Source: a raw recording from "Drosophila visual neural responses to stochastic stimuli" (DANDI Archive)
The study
The authors altered ion channel expression in single cell types of the fly motion-detection circuit to ask how input timing sets its speed tuning. T4 (light edges) and T5 (dark edges) are direction-selective; Mi1 is one of the excitatory inputs to T4.

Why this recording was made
It is one of many sessions across genotypes, not chosen for what it shows, and may be uneventful. This living female overexpresses the potassium channel slowpoke in Mi1. Two-photon imaging (930 nm) of the optic lobe shows T4 and T5 with GCaMP6f, brighter as calcium rises. Left: fluorescence, fixed contrast. Right: dF/F against each pixel's 25th percentile in this clip, from -70.1% (black) to +548.1% (white), dim pixels damped. The clip covers raw frames 1-780 of 12762, four averaged per frame: 195 frames, 0 to 59.69 s, about 0.31 s apart, taking the stated 13 Hz as correct (the series header says 3 Hz). Averaging hides faster changes. The session included sine-wave gratings, but stimulus identity and times in this clip are not stored. Stored frames appear motion-corrected; 80 strongly shifted raw frames were moved back, so black margins and jumps can occur. Stripes or uniform flicker are probably stray stimulus light. Scale is not recorded; the view may be rotated or mirrored.
Question for this clip: does T4/T5 calcium signal change during the minute, and if so where and when?

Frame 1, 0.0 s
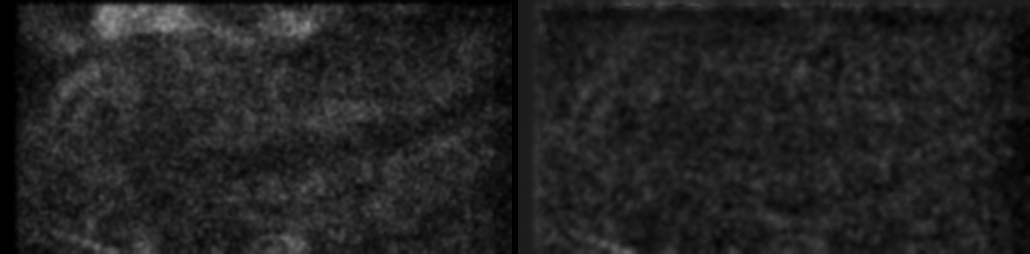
T4 and T5 are the first strongly direction-selective neurons in the fly's motion pathway. From other work, T4 dendrites in the inner medulla collect ON signals, including cholinergic excitation from Mi1, while T5 dendrites in the outer lobula collect OFF signals. Each cell compares inputs from neighbouring points in space that arrive with different delays, and its axon ends in one of four lobula plate layers, each devoted to one motion direction. Motion in the preferred direction depolarizes the cell, opens calcium channels and brightens GCaMP6f.

Here Mi1 carries extra slowpoke, a calcium-activated potassium channel that probably repolarizes it faster and so could shift the speeds T4 prefers. T5 does not rely on Mi1, so it should be affected much less.

At this moment the population appears to be near rest. The sensor outlines faint, elongated bands of neuropil and brighter patches along two edges of the field, which could be dense neurites or cell bodies, but layers cannot be assigned. Their brightness reflects sensor amount as well as calcium. The dF/F map stays close to baseline across the bands, with only grainy variation; the faint streaks near one corner follow tissue edges and may be slight displacement. No layer stands out as active.

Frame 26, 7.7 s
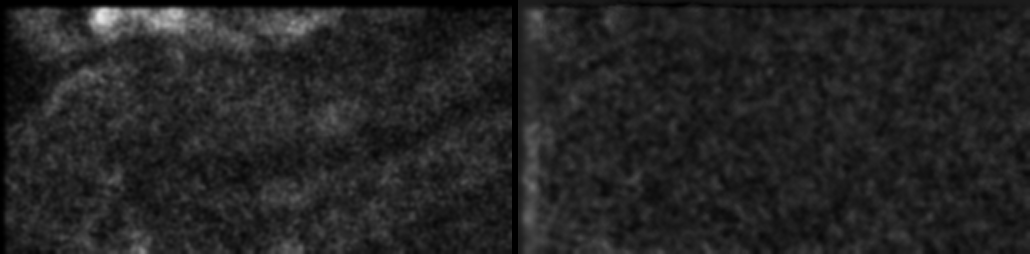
T4 and T5 stay near their resting calcium over these eight seconds, while the brain itself moves. At 5.2 s the bright neurites or cell bodies along one edge disappear, and a bright spot and a broader patch appear in the neighbouring neuropil. By 6.5 s the original anatomy is back. Calcium could brighten or dim a structure, but it would not replace one set of outlines with another, so the paired loss and gain in dF/F most likely means that different tissue moved into the focal plane. In living flies, proboscis, gut or leg movements can shift the brain this way; which one acted here is unknown.

A thin neurite that shows near the bright patches at 2.5 and 3.7 s, then fades, probably reflects a smaller shift in depth. Away from the clip's margins, dF/F at 7.7 s is flat again. No band brightens as a unit, as a lobula plate layer driven in its preferred direction should, so the effect of slowpoke in Mi1 cannot be judged yet.

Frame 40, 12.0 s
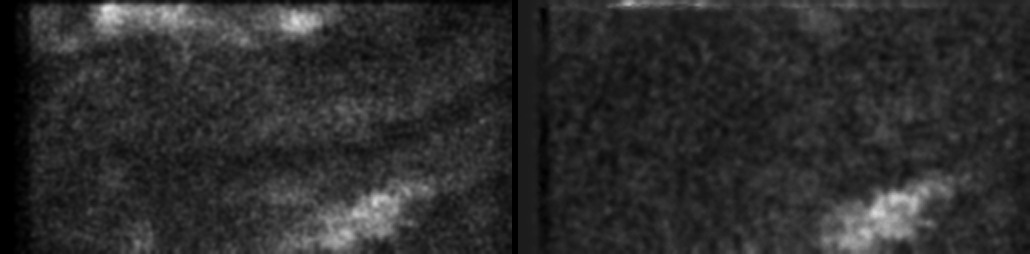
T4 or T5 neurites carry the first convincing calcium wave of the clip, which emerges from a second bout of brain movement. From 9.2 to 10.2 s the bright edge structures dim and shift while other outlines appear; a compact patch that turns up at 9.5 s stays in one place, so it is probably tissue from another plane.

At 10.5 s a bright group of neurites lights at one side margin of the field. At 10.8, 11.1 and 11.4 s further groups light successively farther along the neuropil opposite the edge structures, and by 12.0 s a longer stretch well beyond them is active while the earlier groups are dark. The plane is unstable until about 11.1 s, so the start is tentative. The edge structures are back from 11.4 s, however, and the advance continues, so calcium entry passing from column to column is the better reading.

Across the dark gap a compact segment is also bright at 11.4 s, level with the main front, faint at 11.7 s and gone by 12.0 s. A second layer or neuropil may be seeing the same part of visual space. A moving edge crossing retinotopic columns would produce both, but T4 cannot be separated from T5.

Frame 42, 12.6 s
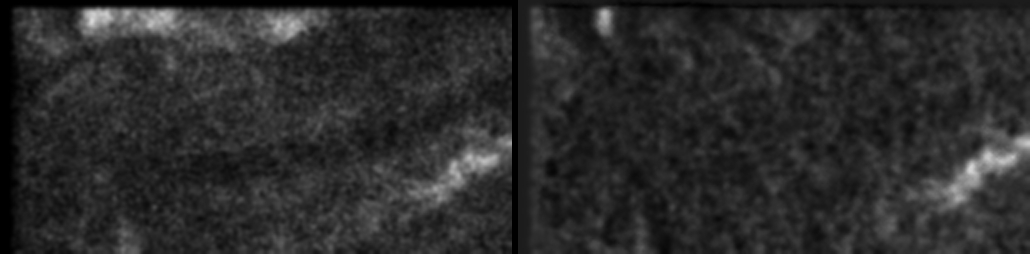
Calcium activity now travels along one strip of T4/T5 neuropil, with new neurites switching on ahead as those behind switch off. The active stretch is broad at 12.0 s. At 12.3 s it is brightest at its leading end, with a fainter, branched trail behind, and by 12.6 s it reaches the border of the field while its starting place is almost back to baseline. Tissue movement cannot easily explain this: the bright edge structures keep their outlines and shift only slightly, in the opposite direction along the field. The small dF/F spot beside them probably reflects that shift.

Neighbouring T4/T5 columns view neighbouring points in space, so an orderly sweep fits a contrast edge crossing the fly's view and driving columns in turn. For these frames, that reading is favoured over a switch between layers. The quick dimming behind is compatible with GCaMP6f's decay over a few hundred milliseconds. Stimulus, direction and cell type remain unknown.

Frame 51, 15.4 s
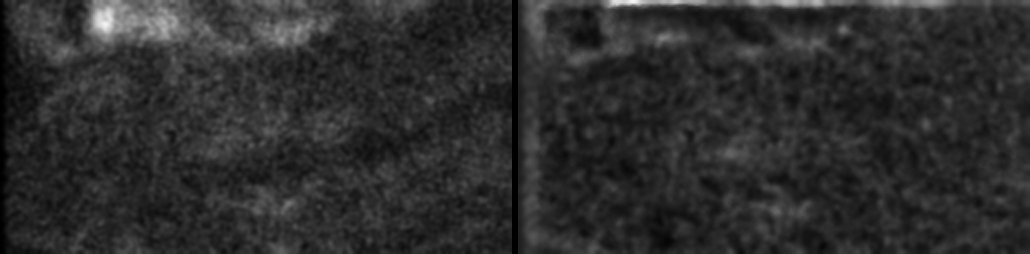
The T4/T5 neurites return to resting calcium as the travelling activity leaves the field. At 12.9 s the rear of the active strip has advanced farther toward the border, where signal is strongest, and short side processes and a fainter neighbouring strand are also lit. By 13.5 s only weak remnants remain; a dim patch at the border lingers at 14.2 s and is almost gone by 14.8 s. Most of the fall takes about 0.6 s, as expected if calcium entry stops and calcium is cleared while GCaMP6f unbinds.

No second front follows along this strip through 15.4 s. That fits a single passing edge, or a stimulus that stopped or is slow to repeat, better than a fast grating driving the same columns repeatedly.

The brain then shifts: at 15.4 s the edge structures sit farther into the field, so the dF/F streaks beside them are probably displacement. The faint mid-field patches are too weak to call a response.

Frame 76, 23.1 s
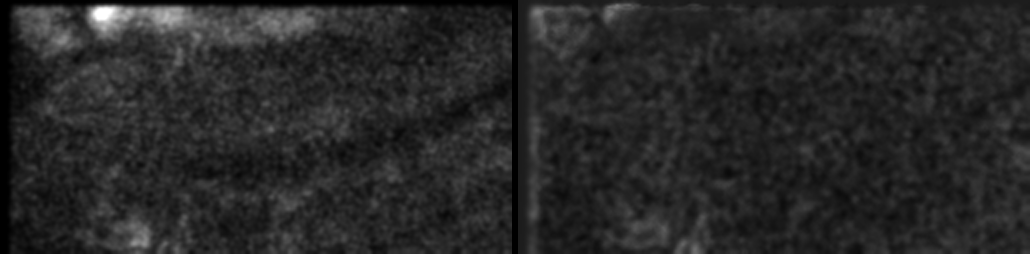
T4 and T5 stay mostly near resting calcium, with small, local rises that do not travel. From 15.7 to 16.3 s a faint patch of neuropil lights just inside the bright edge structures, and dF/F is then nearly flat until about 20.9 s. From 21.2 to 21.8 s a short stretch at almost the same place lights again, more strongly, and is gone by 22.5 s. A weak patch also glows at the side border of the field where the first wave left, until about 22.5 s.

The edge structures keep their outlines and hardly move during the later rise, so calcium entry into a few neighbouring columns is the better reading. Its return to the same site favours real neurites over a chance depth shift. A local feature passing a few receptive fields could drive this, as could spontaneous activity.

By 23.1 s fine strands and a broader patch appear along the border opposite the edge structures, with the brain still in place. New calcium entry there is therefore likelier than a change of plane, though the signal is still faint. No sweep like that at 12 s crosses the field in this interval.

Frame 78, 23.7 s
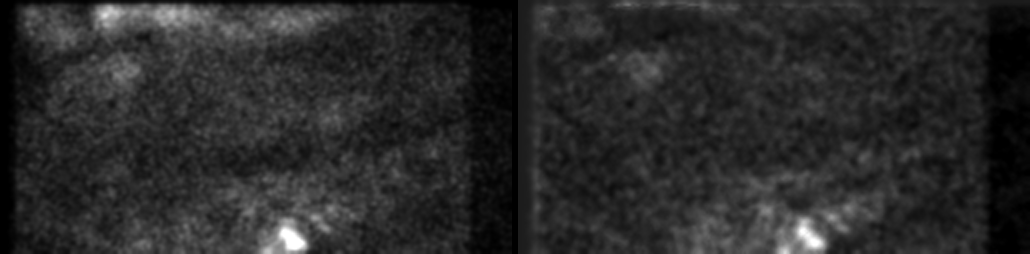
A second travelling calcium rise now recruits T4/T5 neurites along the border opposite the bright edge structures. Fine strands faint at 23.1 s become a cluster of bright, short processes at 23.4 s. By 23.7 s the strongest signal lies well farther along that border, with branches fanning into the neuropil ahead, while the first cluster is nearly dark. It moves in the same direction as the first wave.

A separate patch of neuropil near the edge structures brightens weakly over the same interval, so a second group of neurites may be active too, perhaps in another layer or neuropil.

The brain also shifts by 23.7 s, leaving a dark margin and dimming the brightest edge spot, so part of the change could be a move in depth. But the edge structures keep their arrangement, which favours calcium entry passing between neighbouring columns, as a moving edge would cause. The stimulus remains unknown.

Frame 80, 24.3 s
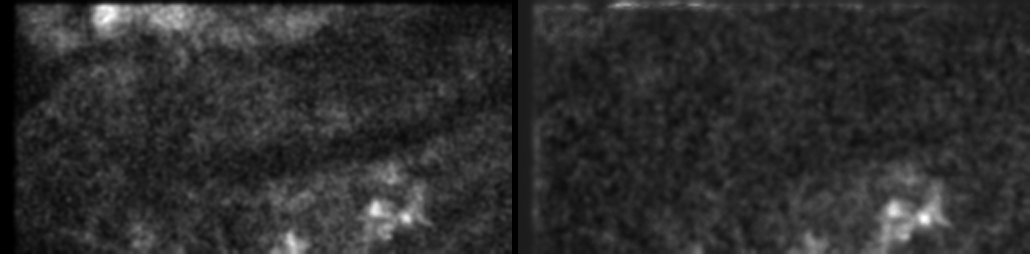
The travelling calcium rise continues along the same strip, as T4/T5 neurites farther on switch on while those behind fade. At 23.7 s the strongest signal is at the border. By 24.0 s it has weakened there, while a diffuse patch of neuropil and a compact knot farther along are lit. By 24.3 s that knot persists and a second, brighter one with forked processes appears just ahead. The diffuse patch has largely dimmed, and the original site keeps only a weak dF/F remnant. The forked shape suggests one or a few columnar arbors, but axon terminals cannot be told from dendrites.

The dark margin closes at 24.0 s as the brain settles back. From 24.0 to 24.3 s the edge structures barely move, so displacement alone is a poor explanation for the advance. Successive columns driven by a moving edge remain the favoured reading.

The weaker patch near the edge structures fades to baseline by 24.3 s, so any second group of active neurites responded only briefly.

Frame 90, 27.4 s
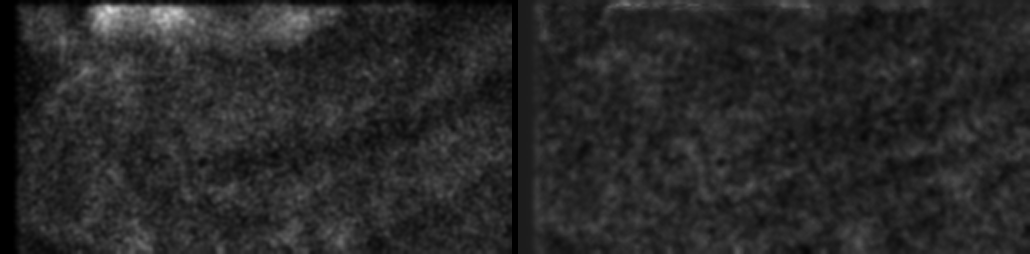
The second calcium wave finishes crossing the T4/T5 strip, and the neurites return to rest. By 24.9 s the forked knots have nearly faded, and a compact bright spot with a short trail behind it lies farther along the same strip, close to the field's border. Only a weak, diffuse remnant remains there at 25.2 s, and it is gone by 25.8 s. From the first cluster at 23.4 s, the front took about 1.5 s to pass, with each site lit only briefly, as expected if a moving edge drives columns in turn.

At 25.2 s a diffuse patch also brightens in the neighbouring band, across the dark gap, with a fainter spot on the near side. The edge structures stay recognisable, so brief calcium entry in other T4/T5 neurites is plausible, perhaps in another layer, but the brain had just shifted and a depth change could contribute.

From 26.5 to 27.4 s dF/F is near baseline, and no new front follows. The streaks along the edge structures are probably displacement.

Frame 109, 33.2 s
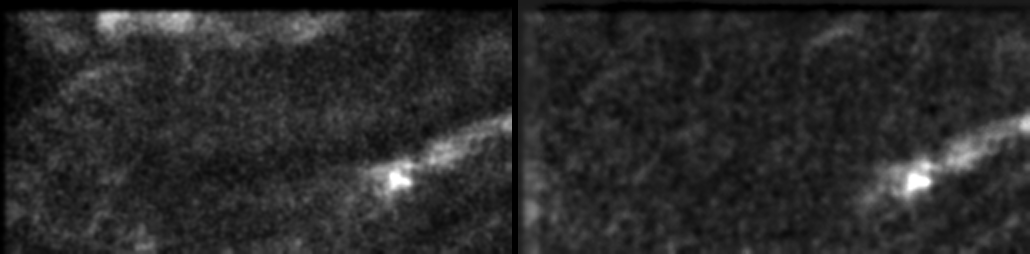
T4 or T5 neurites are active again: a third strong calcium rise enters from a side border and spreads inward. Before it, an arched process lights briefly at 27.7 s below the dark gap and is almost gone at 28.0 s. The edge structures hold their place, so brief calcium entry in one or a few neurites is plausible. From 28.6 to 30.8 s the edge structures repeatedly blur, shift and recover, so the patchy dF/F then is mostly displacement.

A faint rise at the border at 32.3 s becomes strong by 32.6 s, reaches farther in at 32.9 s, and by 33.2 s runs well into the field, ending in a very bright, compact knot with a fainter fringe beyond it. The edge structures shift only slightly, so calcium entry explains the advance, and the knot marks the columns most recently or most strongly driven.

This wave runs opposite to the first two, along neuropil closer to the dark gap. The strip they used lies beside it and stays near baseline, just as this strip was only weakly active or silent when they passed. In other work, adjacent lobula plate layers 1 and 2 hold T4/T5 terminals for opposite horizontal directions, and layers 3 and 4 for opposite vertical ones (PMC5582866). Reversed motion recruiting the partner layer is therefore a good candidate, though nothing yet separates T4 from T5.

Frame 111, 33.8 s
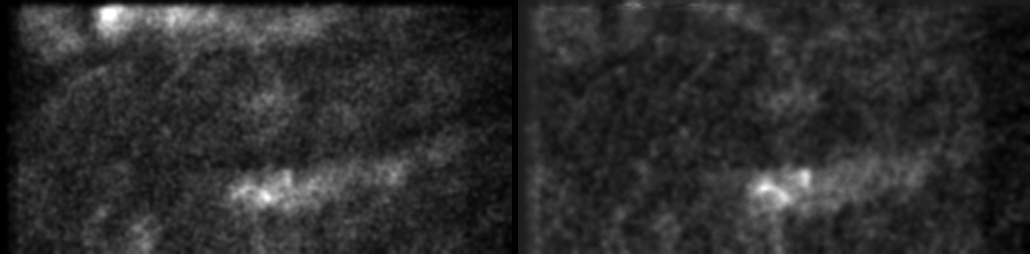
T4 or T5 neurites continue to be recruited in sequence as the third wave travels inward. The knot that was brightest at 33.2 s weakens by 33.5 s, while a smaller cluster lights just ahead with faint signal beyond it. By 33.8 s the strongest activity has moved on to an arched pair of knots, and the earlier site is only a dim trail. The leading edge moves about twice as far in the second interval as in the first, so the advance is uneven from step to step. A contrast edge crossing neighbouring columns remains the natural driver, with patchy labelling or small depth shifts making the steps unequal.

Near the border where it began, calcium is already falling steeply at 33.5 s; the further loss by 33.8 s is partly a dark margin from brain movement. The edge structures shift far less than the front does, so displacement cannot account for the advance. A thin process leaving the strip at the knots may be a neurite of the active cells. The weak patch between the strip and the edge structures could be a second response or a depth change.

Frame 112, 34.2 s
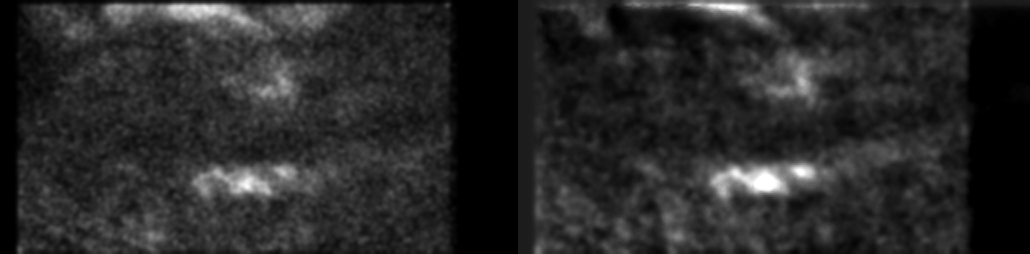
The third calcium wave keeps advancing through the T4/T5 strip, but now the neurites ahead join in before those just behind switch off. A forked process lights beyond the previous leading edge. The knots active at 33.8 s stay bright, and the middle one strengthens, while the longer trail back toward the border fades close to baseline. Calcium entry continuing in the middle columns, or GCaMP6f lagging behind it, would produce this overlap; an edge still crossing their receptive fields remains a plausible driver.

A second group of neurites is probably active too. The weak patch between the strip and the edge structures sharpens into a branched shape at almost the same position along the field, as might happen if another layer or neuropil responds to the same part of visual space.

The brain shifts strongly, however, leaving a wide dark margin and changing the edge structures' outlines. A depth change could therefore contribute to both the extra brightness and the second patch, and the dF/F along that edge is probably displacement.

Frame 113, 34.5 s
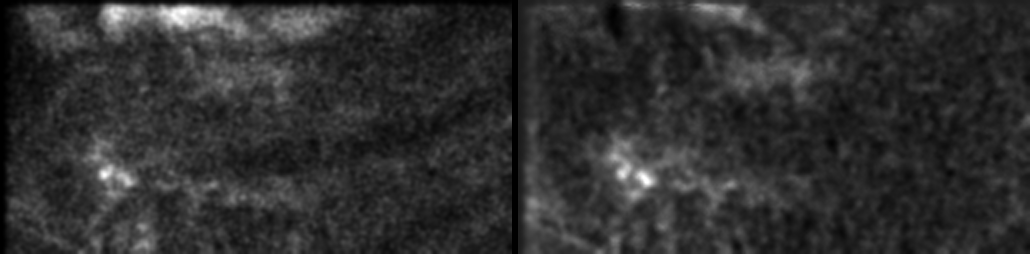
The third calcium wave jumps ahead to a fresh group of T4/T5 neurites. A compact cluster of bright spots with short side processes now lights beyond the fork that led at 34.2 s, while the fork and the knots behind it have dropped to a faint trail along the strip. The front keeps its direction, so a contrast edge reaching further columns remains the favoured driver.

The knots lose most of their signal in one 0.3 s step, which is fast even for GCaMP6f. The dark margin closes and the edge structures regain their outlines over the same step, so some of the brightness and overlap at 34.2 s was probably a depth or registration effect rather than prolonged calcium entry.

The second patch, nearer the edge structures, survives this settling but becomes dimmer and more diffuse. Its persistence favours a real, weaker response in another layer or neuropil, though it does not keep pace with the main front.

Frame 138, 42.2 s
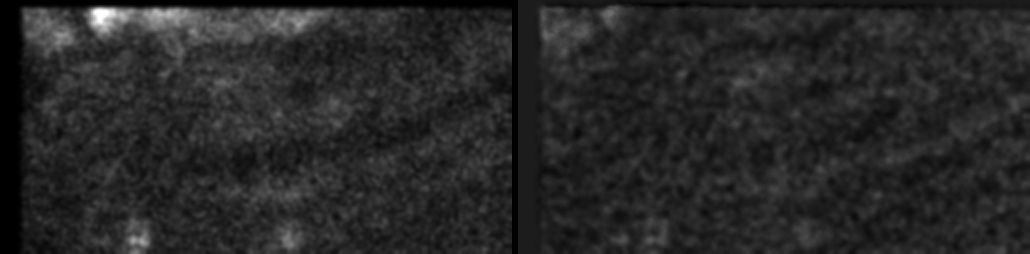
T4 and T5 return to rest after the third wave, with only weak, local activity since. At 34.8 s the front has spread into a broader, dimmer cluster near the far side of the field, with one small spot left on the trail behind; by 35.1 s both are almost gone. Calcium in the last columns therefore falls within about 0.6 s of their peak, and no new front follows.

From 36.3 to 37.5 s a broad, diffuse patch of neuropil brightens near the edge structures, then fades to a faint remnant over the next two seconds. A group of neurites in another layer may be active. The edge structures lie slightly farther into the field and look brighter then, so a depth change could contribute. At 40.9 s a short oblique streak peaks along a mid-field band, after a faint start about half a second earlier, and is gone by 42.2 s. The edge structures stay similar, so a small calcium rise in a few neurites is plausible, though it is weak.

The three clear waves began roughly 9 to 13 s apart, and the third ran opposite to the first two. A stimulus repeated in changing directions would give this pattern. No fourth is visible by 42.2 s.

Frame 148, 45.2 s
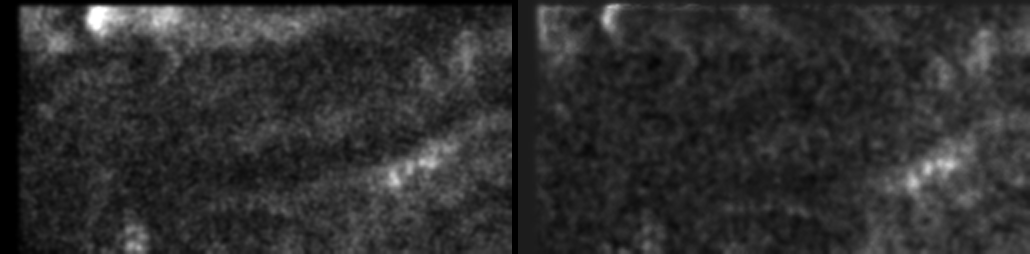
T4 or T5 neurites become active for a fourth time, after about two seconds near baseline. dF/F is flat from 42.8 to 44.3 s. At 44.6 s a weak, diffuse rise appears in the neuropil toward one end of the bands. At 44.9 s it is a broad active area near the field's border, and by 45.2 s calcium is concentrated in a row of bright knots along the band beside the dark gap, with a fainter tail reaching that border. The leading edge has moved inward between these views, in the same direction and along the same strip as the third wave. The beaded row probably reflects arbors of several neighbouring columns.

Across the gap, weaker patches rise from 44.9 s at about the same distance from the border, perhaps in another layer or neuropil. The edge structures keep their arrangement, and the thin dF/F rims there are probably displacement. One of the paired spots at the opposite border fades earlier, so a small depth change is possible, but it would not readily create this row.

The onset comes about 12 s after the third wave's, which strengthens the case for a repeated stimulus.

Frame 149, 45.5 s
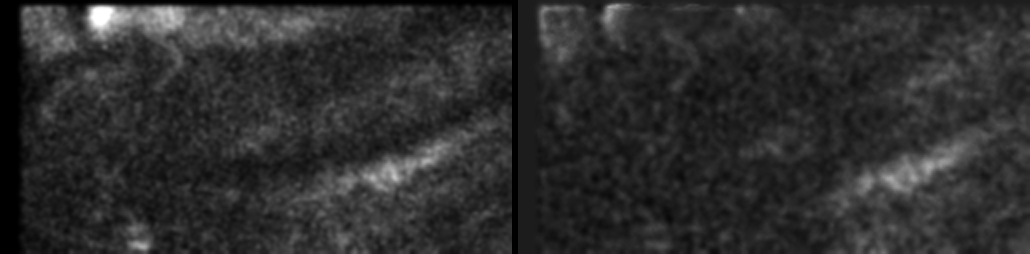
The fourth calcium rise is now spreading along its band, as further T4/T5 neurites switch on ahead, on the side away from the field's border. The three knots lit at 45.2 s remain at nearly the same places but are dimmer, while new, softer knots appear ahead of them and faint signal reaches farther still. Because the old knots hold position, added calcium entry in neighbouring columns explains the advance better than sliding tissue does.

Like the third wave at 33.2 s, this one lengthens without yet clearing behind: the tail to the border is still lit and looks more continuous. A wider edge, several columns driven together, or GCaMP6f still decaying in the first columns could each do this.

Across the dark gap, the two weak patches give way to a diffuse streak, and a faint patch rises mid-field. A fine neurite beside the edge structures is also clearer, so a small depth change may contribute to these weaker signals and to the softer knots.

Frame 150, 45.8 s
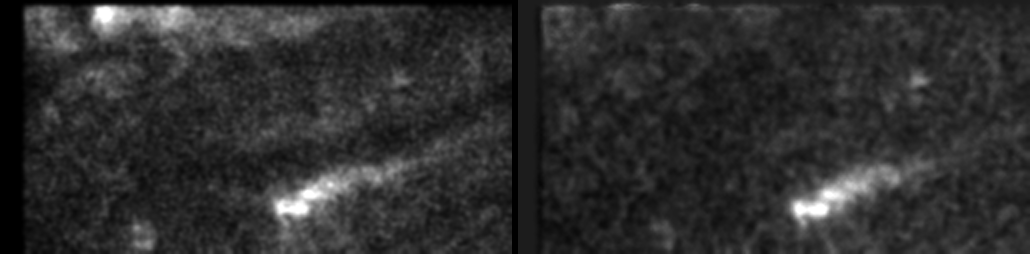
The fourth calcium rise is now clearly a travelling wave: T4/T5 neurites farther along the band switch on strongly while those nearer the field's border switch off. Neuropil that carried only faint signal at 45.5 s now holds a pair of very bright knots, with another just behind them. The columns that were brightest then have dimmed to a graded trail, and the tail to the border is almost dark. That gradient fits GCaMP6f still decaying in columns the drive has left, so the lengthening at 45.5 s was probably a brief overlap rather than sustained activity in all of them.

The edge structures barely move, so displacement cannot explain the advance. A moving contrast edge remains the likely driver. A short process leaving the knots is probably a neurite of the active cells.

Across the gap, the diffuse streak gives way to one small spot, and the mid-field patch fades. The second response is weak here, but since 45.2 s it too has shifted away from the border, as it should if another layer or neuropil is following the same edge.

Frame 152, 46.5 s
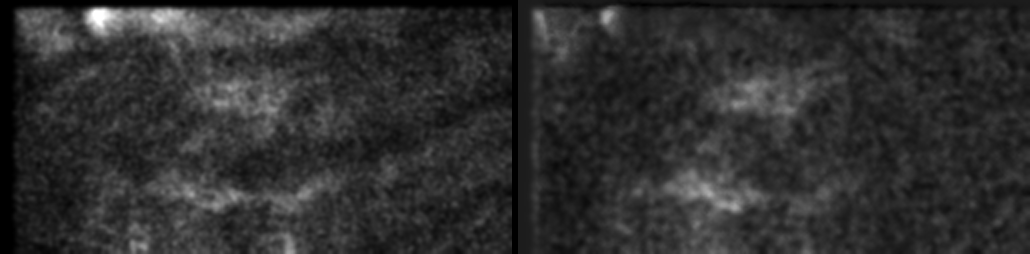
The fourth calcium wave moves on to T4/T5 neurites farther along the band while a second group in the parallel band across the dark gap grows stronger. At 46.2 s the bright knots hold position and stay almost as bright, their trail shortens, and faint branched signal appears ahead. By 46.5 s the knots are nearly dark and those neurites carry a broader but weaker response, so the front advances as it loses strength, perhaps because fewer cells are driven or the active arbors lie partly out of plane.

Across the gap, a small patch at 46.2 s becomes a wider, brighter one by 46.5 s, displaced the same way and roughly level with the main front. Two retinotopic layers seeing the same edge, or dendrites and terminals of related cells, could produce it.

The brain shifts slightly, probably explaining the dF/F rims on the edge structures, but far less than the front moves. A small depth change may still contribute to the later dimming.

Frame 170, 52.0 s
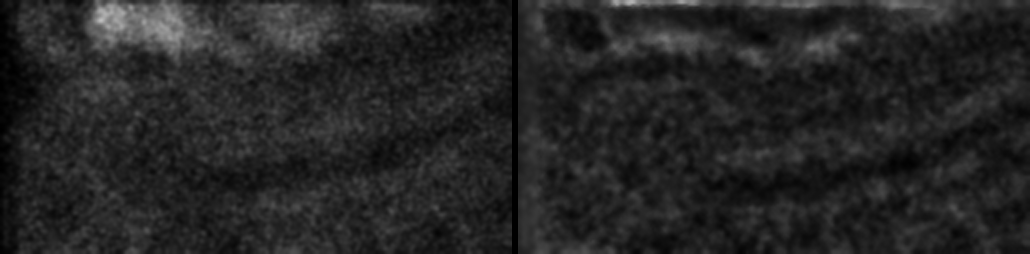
T4 and T5 return to rest as the fourth wave ends, and no comparable response follows. At 46.8 s the main front reaches a last, weaker group of branched neurites farther along its band, and the active group across the dark gap has moved on in the same direction. Both are faint at 47.1 s and near baseline by 47.4 s. Their loss within the same 0.6 s suits a shared drive ending, with calcium cleared as GCaMP6f unbinds.

Only weak, local signals come later: a faint mid-field patch at 48.3 s, and a small spot at 50.2 s in the band that carried the main wave, almost gone by 51.1 s. The spot may be brief calcium entry in a few neurites. A thin process near the edge structures also brightens from 50.2 to 51.1 s, but dF/F there is weak and it could be entering the focal plane.

By 52.0 s the brain has shifted: the edge structures spread inward and the paired spots at the opposite border disappear. The dF/F bands following tissue outlines and the dark gap are therefore probably displacement, not recruitment of a whole layer.

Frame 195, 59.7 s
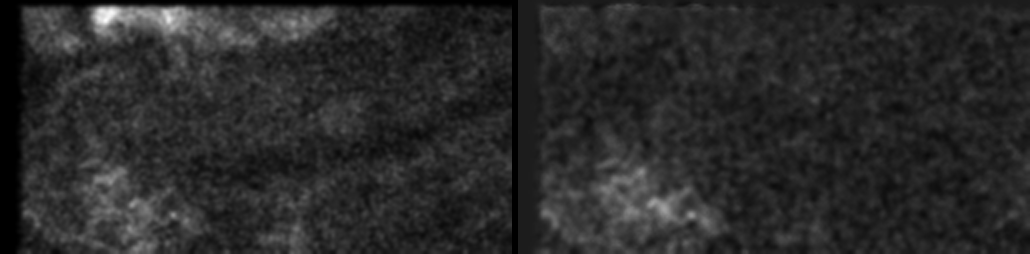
T4 or T5 neurites switch on a fifth time as the clip ends, and this activity travels too. From 54.2 to 58.5 s the edge structures repeatedly move and change outline, and the weak arc in dF/F at 56.0 s follows tissue borders, so it is probably displacement. By 58.8 s the anatomy is back and it stays steady to the end.

A narrow rim of neuropil at one side margin brightens at 59.1 s. At 59.4 s it is a rounded patch just inside that margin, and at 59.7 s a broad group of fine, branched processes is lit farther in, toward the border opposite the edge structures. With the tissue still, calcium entry passing through neighbouring arbors is the better reading. The first wave appeared to start at this margin as well, and this one runs in the same direction, opposite to the third and fourth. How far it goes is not seen.

Its start comes about 14 s after the fourth wave's, somewhat longer than the earlier gaps, so a strictly periodic stimulus is less certain. Calcium clearly does change this minute, in brief local waves, but slowpoke's effect on timing cannot be judged without stimulus times and a matched comparison.

